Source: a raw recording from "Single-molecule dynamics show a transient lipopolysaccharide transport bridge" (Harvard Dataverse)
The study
The authors follow single dye-labelled subunits (LptA, B, C, D or E) of the lipopolysaccharide (LPS) transport machine in bacteria, inferred to be live Escherichia coli. Recordings cover different subunits, LptC variants, an LptC-LptA fusion and LpxC inhibition, with controls, to measure movement and spot lifetimes.

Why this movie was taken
It is one of many tracking recordings, here of cells with arabinose-inducible extra wild-type LptC, induced (concentration unknown); uninduced controls exist. Yellow to white: labelled LptB, the inner-membrane complex's cytoplasmic ATPase (dye unknown), by TIRF, which lights only the cell side next to the coverslip. Blue: cell bodies from one inverted phase-contrast still taken about 27 s earlier, repeated in every frame; it cannot show change and may be offset. 150 frames, 0.10 s apart, 0 to 15.2 s, the start of a 51 s recording; no stimulus recorded. Spot-rich 30.7 µm crop, 0.080 µm per pixel, smoothed, background-subtracted, fixed contrast (brightest objects saturate), no bleach or drift correction. Spots may vanish by bleaching, blinking or leaving the lit zone; some may be dye on the glass. Brightness and spot counts are not comparable between movies.

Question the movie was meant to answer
Where are LptB spots in cells with extra LptC induced, and do they move, stay put, appear or disappear over 15 s?

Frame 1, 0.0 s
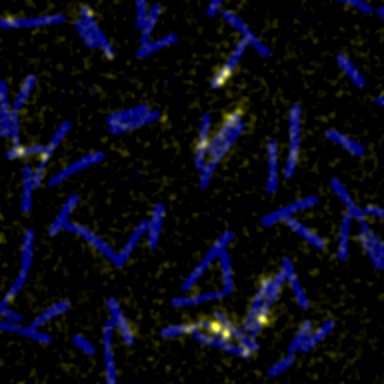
These E. coli cells export LPS from the inner membrane, where it is finished, to the outer membrane through the Lpt machine. Known from other work, an LptB dimer on the cytoplasmic side hydrolyses ATP, driving LptF and LptG to pull LPS from the bilayer and pass it to LptC, then along an LptA bridge to LptD/E. LptB has no membrane anchor, so a labelled spot reports the complex it is bound to: an unbridged complex should diffuse in the inner membrane, while one tethered to the nearly immobile outer membrane should stay put. Extra LptC could change how many complexes carry LptC or form bridges, perhaps also by competing for LptA; the tracks test whether LptB mobility changes.

At the start, detectable LptB is sparse and uneven. One rod carries two adjoining spots near its pole, a few others have single spots or faint haze, and many show none, probably because few subunits are labelled or lie on the illuminated side. The brightest spots, in and beside a cell cluster, may each contain several LptB molecules. Two sit close to cell edges or gaps, so dye on glass or an offset from the earlier phase still remains possible. One frame cannot separate tethered from diffusing complexes.

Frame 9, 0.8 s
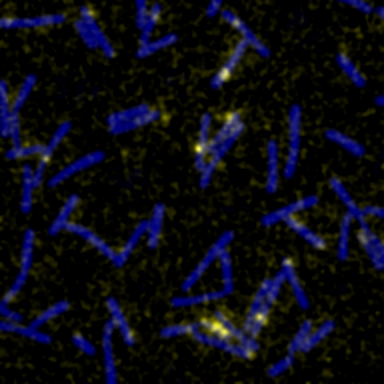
LptB is already showing a mixture of persistence and movement. In the pair near one rod's pole, the inner LptB spot keeps its place within about 0.1 µm, while the poleward one, 0.7-0.8 µm away, dims at 0.2 s, brightens again at 0.4-0.5 s and is no longer distinct by 0.8 s. This fits two labelled complexes, one held and the other blinking or passing in and out of detection. In the slender rod beside the compact cell group, a brighter LptB spot persists and creeps about 0.5 µm along the rod and toward its edge, so it is probably not rigidly fixed, although brightness changes or overlapping molecules could also shift its apparent centre.

By contrast, one of two LptB spots in the branched cell group is lost within about 0.3 s, apart from faint flickers, while its neighbour stays. Bleaching, or diffusion out of the lit zone, could explain that; it need not mean a bridge came apart. The bright cluster lower down remains but its spots blur together. Spots that stay put are compatible with outer-membrane tethering, but under a second is too short to exclude slow diffusion. The spot just outside a cell group also stays, keeping dye on glass possible there.

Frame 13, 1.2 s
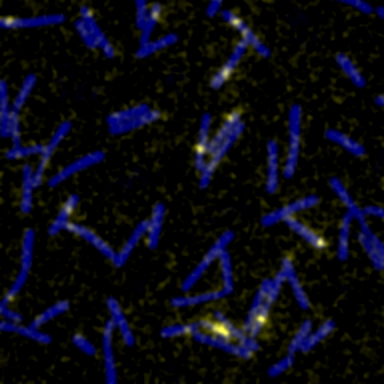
LptB is behaving in two ways: some complexes hold their position while others come into or leave detection within a frame or two. In the packed cells beside the bright cluster, one spot stays within roughly 0.1-0.2 µm throughout, as expected for a complex held by an LptA bridge, though slow diffusion would look similar over 0.4 s. The slender rod's LptB dims around 1.0 s and recovers at nearly the same place, so its earlier creep has not continued and may have been partly brightness fluctuation.

At the pole of a T-shaped pair's stem, LptB becomes prominent at 1.0 s, dims and brightens again. A short rod and its neighbour show two spots at 1.1 s, but mainly the short rod's remains. These could be complexes diffusing into the lit side or dyes blinking, rather than new bridges forming. Losses also occur where rods meet in a branched group and just outside another group; that latter spot could still be dye on glass that bleached.

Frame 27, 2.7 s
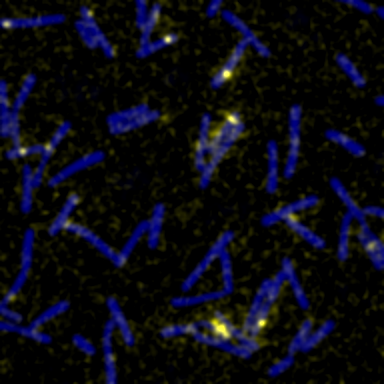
Over the next 1.5 s the LptB spots separate further into long-lived and brief ones. Near the end of the stem in the other T-shaped arrangement, the inner LptB of the original pair stays within about 0.2 µm, dimming near 2.1 s and recovering in place by 2.4 s. That is what outer-membrane tethering would give, with the dip probably blinking. LptB in the packed cells beside the bright cluster also persists, but wanders about 0.3-0.4 µm along the cell, so it may be slowly mobile or only loosely held. At the compact group's pole, LptB that has been dim since the start brightens from 1.9 s as its centre shifts about 0.3 µm, so a second labelled complex has probably joined it.

Other LptB is brief. The T-shaped pair's pole spot, prominent since 1.0 s, is gone by 1.7 s. In the slender rod LptB fades between 1.7 and 2.1 s and comes back only weakly at 2.5-2.6 s, near its old site. Bleaching, blinking or diffusion out of the lit zone could explain both; neither shows a bridge breaking. New LptB appears by 2.1 s near the outer pole of one rod in a small three-rod group and stays within about 0.2 µm to 2.7 s, so a complex may have arrived and been captured, or a dye recovered from blinking.

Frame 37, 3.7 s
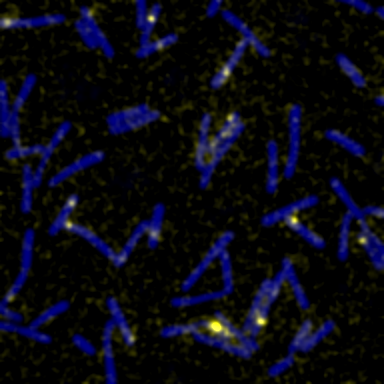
LptB again shows stable and short-lived spots, and in the farther T's stem the two labelled complexes seen at the start can be told apart again. The long-lived inner spot holds its site while LptB reappears 0.5-0.6 µm toward the pole; the two overlap from about 3.1 s and are distinct at 3.4-3.5 s. By 3.7 s the poleward one is nearly lost and a dimmer spot remains at the original site. The first is probably still tethered, while the second diffused in or its dye blinked on.

In the compact cell group, LptB appears by 2.9 s well inside the pole spot, stays within about 0.2-0.3 µm, and fades by 3.7 s. The pole signal drops sharply after 3.2 s, but only to its earlier dim level and place, so the complex that joined there has lost its dye or left the lit zone while the first one stays.

At the nearer T's junction, LptB brightens at 3.4 s and remains. In the three-rod group, the newcomer near the outer pole travels about 0.7 µm along its rod toward the branch, dimming as it goes, so any capture was brief and the complex now behaves as if diffusing in the inner membrane. The spot in the packed cells stays nearly still, which favours loose tethering over free diffusion.

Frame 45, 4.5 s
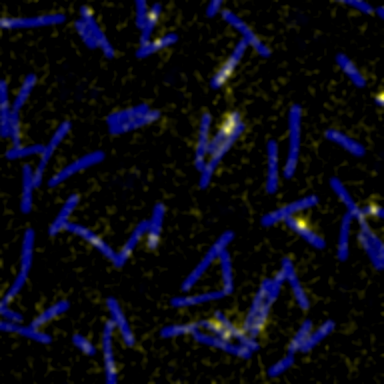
LptB detection turns over while several binding sites keep their positions. In the packed cells, the long-lived LptB spot stays within about 0.2 µm and, after a dip at 4.2 s, is bright until 4.3 s, then drops within about 0.2 s to a faint remnant without travelling away. Such a step fits a held complex whose dye was lost, though movement out of the lit zone or release remains possible. The neighbouring bright cluster resolves again into two spots by 4.0 s, then declines over a few frames, supporting several labelled LptB molecules there.

In the T-shaped pair nearest these cells, LptB at the junction disappears by 4.0 s. Another spot emerges about 0.7 µm farther along the stem at 4.2 s and brightens in place; it may be the same complex after a move or a different one. In the other T's stem, two LptB spots reappear around 4.1 s, consistent with blinking or repeated return. LptB also rises near the compact group's pole from 4.4 s, as an elongated patch suggesting motion or several complexes.

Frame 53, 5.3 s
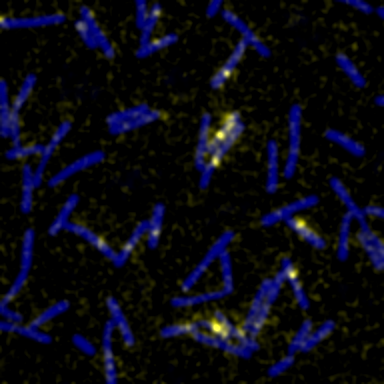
In the compact cell group, LptB appears to switch from moving to staying put. The patch near the pole separates into two spots, and the inner one shifts about 0.5 µm inward by 4.8 s, then stays within about 0.2 µm through 5.3 s. A diffusing complex may have been captured by an LptA bridge, though two blinking complexes could mimic the step. Farther along the group, another LptB spot emerges around 4.9 s and persists with slight drift.

LptB in the nearby T's stem keeps its site since 4.2 s, despite a dip and brief elongation at 5.2 s, favouring tethering. New LptB becomes clear by 5.0 s where two rods meet beside the packed cells. Elsewhere, LptB in the branched group beside the T fades in place by 5.3 s, as bleaching or exit would give. The bright cluster dims at 5.0 s but recovers, so its earlier decline need not reflect permanent dye loss; blinking or exchange probably contributes.

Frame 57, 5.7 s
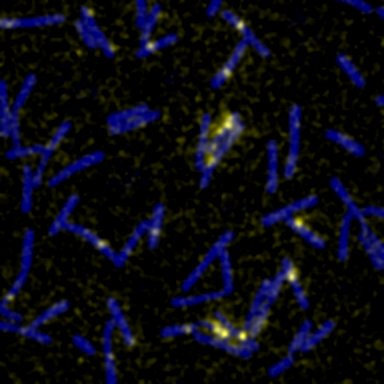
LptB in the compact group separates again into complexes that can be compared. The spot that seemed captured inside the pole keeps its site through 5.6 s while a second brightens about 0.9 µm poleward from 5.5 s. By 5.7 s the inner spot is weak and the poleward one remains. Because the two coexist, this is probably one dye going dark near another, not one complex jumping, and the earlier apparent capture could also have been blinking. The group's lower LptB spot shifts sideways by about 0.4 µm and dims, so it looks only loosely held.

The clearest mover is LptB in the three-rod group. After lingering midway along its rod, it advances about 0.5 µm toward the branch after 5.4 s and is now roughly 1.5 µm from where it lit up near the outer pole at 2.1 s. That is far more than a tethered complex should cover, so it is probably unbridged and diffusing in the inner membrane. LptB in both T stems holds position, and that fits continued tethering. New spots persist on the farther T's crossbar from 5.5 s and beside the bright cluster from 5.4 s, whereas one at a paired rod's end is prominent only at 5.6 s.

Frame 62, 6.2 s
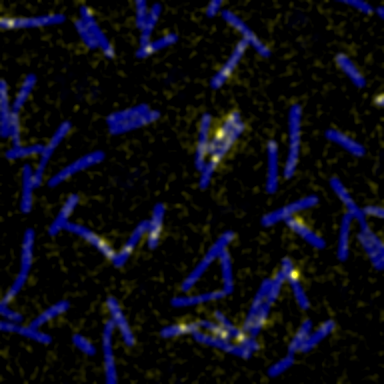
Several LptB sites dim and then brighten again in place, which suggests the complexes stay put while their dyes blink. In the T stem nearest the packed cells, LptB fades after 5.8 s, is barely detectable by 6.1 s and brightens at nearly the same site at 6.2 s; a new complex stopping there is less likely. In the compact group, the inner polar site brightens again at 5.8 s beside the poleward spot, dims at 5.9 s while the poleward one is at its strongest, then persists from 6.0 s as the poleward one is lost. Both are visible at 5.9 s, so two complexes with alternating dyes explain this better than one hopping between sites. The group's lower spot wanders about 0.5 µm and returns, so it is at most loosely held.

LptB where two rods meet brightens from 5.8 s while keeping its position, as tethering predicts; a second labelled molecule may have joined it. On the farther T's crossbar LptB fades in place, but the stem spot persists, dimmer by 6.2 s. LptB in a short rod at the field's edge lights up from 6.1 s at the place where it also showed at 4.4-4.9 s, so a complex there has probably relit.

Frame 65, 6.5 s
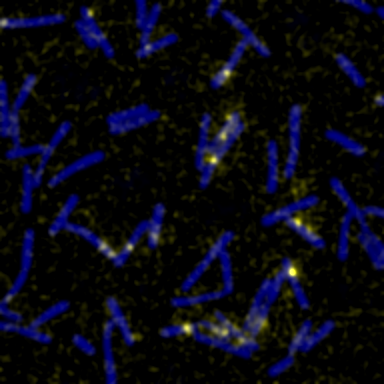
LptB positions mostly hold, but several spots show the small shifts expected of loosely held or slowly diffusing complexes. In the compact group, the inner polar spot moves gradually by about 0.3 µm toward the cell's interior, stays bright through 6.4 s, then drops within one frame. That weakens strict tethering there; dye loss or overlapping blinking molecules could also shift its centre. The group's lower spot stays within about 0.2-0.3 µm and brightens.

LptB where two rods meet shifts about 0.2-0.3 µm after 6.3 s, so it is no longer strictly fixed. Beside the bright cluster, LptB creeps a similar distance along its rod while brightening. By contrast, the farther T's stem spot regains brightness in place, supporting tethering with fluctuating dye. In the nearer T, LptB keeps its site while another weak spot lights up about 1.2 µm along the stem at 6.3 s and faintly again at 6.5 s, probably a separate complex. LptB in the short rod at the field's edge dims in place, compatible with bleaching or blinking.

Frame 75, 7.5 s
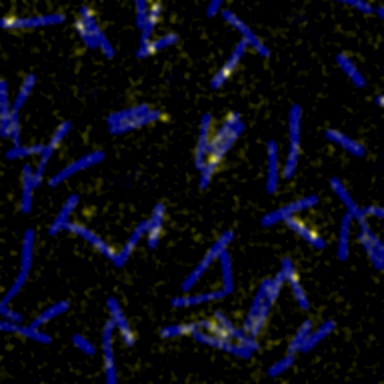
At the site where two rods meet, LptB probably loses the signal of one labelled molecule and keeps that of another. The site stays intense through 7.0 s, drops within about 0.2 s, and leaves a dimmer spot that lies roughly 0.5 µm along one rod by 7.5 s. This supports the earlier idea of two molecules there, and the remaining one does not look rigidly tethered. A bridge breaking is not needed to explain the drop; bleaching would do it.

In the nearer T's stem, LptB creeps about 0.5 µm away from the junction by 7.3 s, so the tethering read from its earlier stillness now looks loose or intermittent. At 7.5 s the second site farther along brightens while the first dims; both are visible, arguing for separate complexes.

The compact group's lower LptB moves about 0.6 µm along the group toward the pole by 6.9 s and is lost by 7.2 s; at 7.4-7.5 s LptB is back at the original site. A mobile complex may have left or returned, or a second, held one relit. The farther T's stem spot keeps its site. New LptB persists from 7.2 s in the three-rod group.

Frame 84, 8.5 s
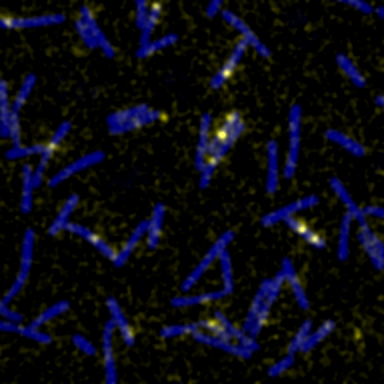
LptB in the nearer T's stem now clearly belongs to at least two complexes. Both spots are visible together, about 1.2-1.4 µm apart; the outer dims at 8.2 s while the inner stays bright, and both are strong by 8.4 s. Each stays within about 0.3-0.4 µm, so the inner complex's earlier creep has not become sustained travel, consistent with loose tethering.

In the compact group, LptB appears well inside the pole by 8.4 s and persists. It lies within about 0.1 µm of where LptB was lost near 6.5 s, so the same held complex may have relit, or another arrived at a lasting site. The lower LptB spot dips at 7.9 s and recovers nearly in place, as a held complex with blinking dye would. The farther T's stem spot does likewise.

Where two rods meet beside the packed cells, LptB brightens and broadens at 7.8 s, then is lost by 8.2 s; two molecules may have overlapped briefly before bleaching or leaving the lit zone. LptB near a slender rod's pole lasts only about 0.2 s, fitting a passing complex or a blink.

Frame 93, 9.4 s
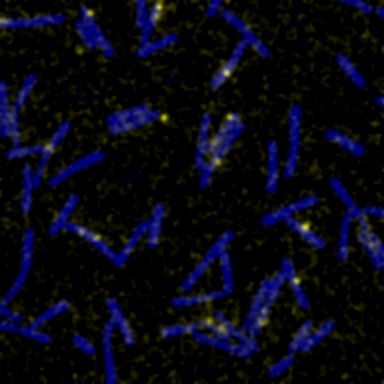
LptB loses two of its brightest signals within about 0.2-0.3 s. In the nearer T's stem, the outer LptB stays strong through 8.6 s, is gone by 8.8 s and does not return, while the inner one remains. Such an abrupt loss without travel fits dye loss or exit from the lit zone. The inner LptB fades by 9.2 s and recovers within about 0.3 µm, supporting loose tethering with blinking.

In the compact group, LptB inside the pole fades by 9.0 s, so its earlier persistence was brief. The polar spot keeps its site, while the lower LptB drifts about 0.5 µm, too much for strict tethering.

Where two rods meet beside the packed cells, LptB flashes at 8.6 s about 0.4 µm along the right arm from where it was last seen at 8.2 s, dims but stays detectable, then brightens in place by 9.4 s. One held complex with a fluctuating dye, or a second one near the first, would explain this. An isolated spot away from any cell shows only at 8.5-8.6 s; such brief off-cell dye is a reminder that disappearance alone cannot report bridge release.

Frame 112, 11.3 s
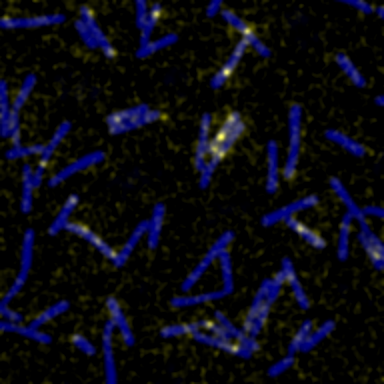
LptB continues to hold a few long-lived sites while dyes switch around them. In the farther T's stem, LptB stays within about 0.2 µm, still the best candidate here for an outer-membrane-tethered complex. At the same T's junction, another LptB spot appears by 9.7 s and stays within about 0.3 µm through 11.3 s, so it is held on arrival or simply became visible in place. In the nearer T, the inner LptB nearly disappears at 10.7 s, then returns by 11.0 s within 0.3-0.4 µm, again supporting blinking with loose tethering. LptB at a slender rod's pole likewise lights up at 10.0 s and 11.0 s at one site.

Where two rods meet, LptB on the right arm is bright from 9.7 to 10.8 s while shifting about 0.4 µm, then falls to a weak signal that persists to 11.3 s; one dye of two going dark would give this. In the compact group, the lower spot fades early; two mid-body LptB spots emerge between 11.0 and 11.3 s. The upper one is at the site inside the pole that was lit at 8.4-8.7 s, so a held complex has probably relit; the lower one is too recent to classify.

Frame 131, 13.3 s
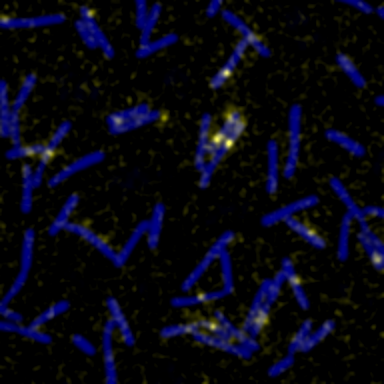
LptB shows holding and travelling side by side. Where two rods meet, LptB on the right arm brightens at 11.5 s, disappears, and returns at almost the same place at 12.6 and 13.3 s, so a complex probably stays bound while its dye switches, though a second complex could have stopped there. In the compact group, the upper mid-body LptB fades by 11.7 s and relights within about 0.2 µm by 12.6 s. The lower one dims but can be followed in nearly every frame, moving about 1 µm toward the group's pole until by 13.3 s it lies beside the upper one, about 1 µm away. At the lower edge of the bright cluster another LptB spot drifts about 0.7 µm along its rod between 11.3 and 13.0 s. Both are what unbridged complexes diffusing in the inner membrane would do.

LptB in the farther T's stem again holds its site through a dip at 13.0 s, while the junction spot is lost by 12.2 s. In the nearer T, LptB dims and re-emerges about 0.7 µm farther out by 12.6 s: either the complex moved, weakening loose tethering, or a different one lit up. A bright off-cell spot at 11.9 s is brief, probably dye that is not in a cell.

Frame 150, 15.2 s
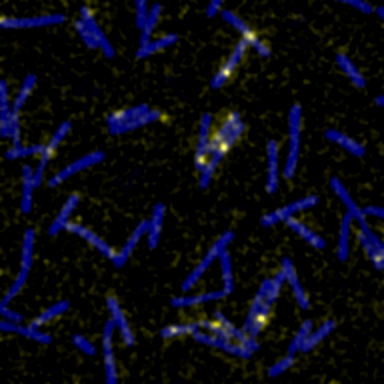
LptB again relights at fixed sites, supporting bound complexes with switching dyes. In the compact group, the paired mid-body spots are lost by 13.6 s, and one recurs within about 0.4 µm at 13.9 s. Farther down, where two rods meet, LptB shows at 14.3 s, is missing at 14.6 s and returns within about 0.2 µm at 14.9-15.2 s, about 2 µm from the mid-body spot, so they are probably separate complexes.

LptB in the farther T's stem never leaves its site, still the best tethering candidate. Its junction spot, lost by 12.2 s, flashes at 13.4 s and is steady again from 14.8 s, so that loss may have been blinking. LptB in the packed cells brightens from 13.6 s, close to its site of the first seconds, and holds position. By contrast, LptB fades in the nearer T's stem by 13.5 s, leaving only faint flickers, and at the right arm where two rods meet by 14.0 s, as bleaching or exit would give.

A caution is that a spot just off a cell end also flickers in place, and its position scatters by about 0.04 µm, the same as the farther T's stem spot. If it is dye on glass, stillness alone does not prove a bridge. Whether extra LptC alters LptB mobility needs the uninduced control.

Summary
In E. coli, LptB hydrolyses ATP on the cytoplasmic side of the inner membrane to drive LPS through LptF/G to LptC, then along an LptA bridge to LptD/E. LptB bound to an unbridged complex should diffuse, while a bridged complex should be held by the nearly immobile outer membrane.

Over 15 s, detectable LptB stayed sparse and behaved in three ways. A few spots hardly moved: the farther T's stem spot (position scatter about 0.04 µm) and a dimmer one at the compact group's pole, both detectable almost throughout. Many wandered 0.2-0.6 µm, as in the packed cells and the nearer T. A few travelled: LptB in the three-rod group went about 2 µm along its rod between 2.0 and 6.3 s, with spread growing steadily in time (roughly 0.06 µm²/s, from one track), and LptB in the compact group moved about 1 µm between 11.5 and 13.3 s. Some signals were lost abruptly, as at 4.3-4.5 s and 8.6-8.8 s, and some sites relit. Dye switching probably caused much of this turnover, and no bridge was seen forming or breaking.

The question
The movie answers this partly. LptB spots lie along cell bodies, near poles and where rods meet, concentrated in a few cells; a few lie off cells. Some stay put for 15 s, others wander or travel up to about 2 µm, and many appear and disappear: the nearer T has two spots at 8.5 s and neither clearly at 15.2 s. The stillest LptB is no stiller than a spot off the cells, so dye on glass beneath a cell is not excluded. Stillness is also not specific: in other work the outer-membrane receptor FepA and the inner-membrane protein TonB were confined within about 0.18 and 0.27 µm (PMC5147803). The movie cannot separate bleaching, blinking or exit from release, or prove tethering. It also cannot show whether extra LptC changes mobility; uninduced recordings contain both still and wandering spots too, but need matched tracking of many more molecules.

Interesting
1. LptB relights at the same sites, even after long gaps: the packed-cell site is bright to 4.3 s and again from 13.6 s, and one site inside the compact group's pole lights at about 2.9, 4.8, 8.3 and 11.3 s. One held complex may blink, or different LptB molecules may visit a lasting bridge site. Recurrence is fairly certain, the cause is not. Fixed cells would measure blinking; two-colour LptB labelling would test exchange.

2. LptB in the three-rod group lingers and then moves on, near the pole until 2.7 s and midway along the rod from about 4 to 5.4 s. Bridges might form and dissolve, or pauses may be chance in a random walk or overlapping dyes. The travel is fairly certain, its pauses are not. Sparser labelling, diffusion-state analysis and LptA depletion would test it.

3. LptB signal is uneven between cells: the compact group and bright cluster repeatedly show several spots, many rods few or none. Uneven labelling, cell overlap or focus may explain this; so could cell-to-cell variation in arabinose induction, known at sub-saturating arabinose (PMC3935871). The pattern is clear, its cause uncertain. A reporter of LptC level, with total LptB labelling, would separate these.

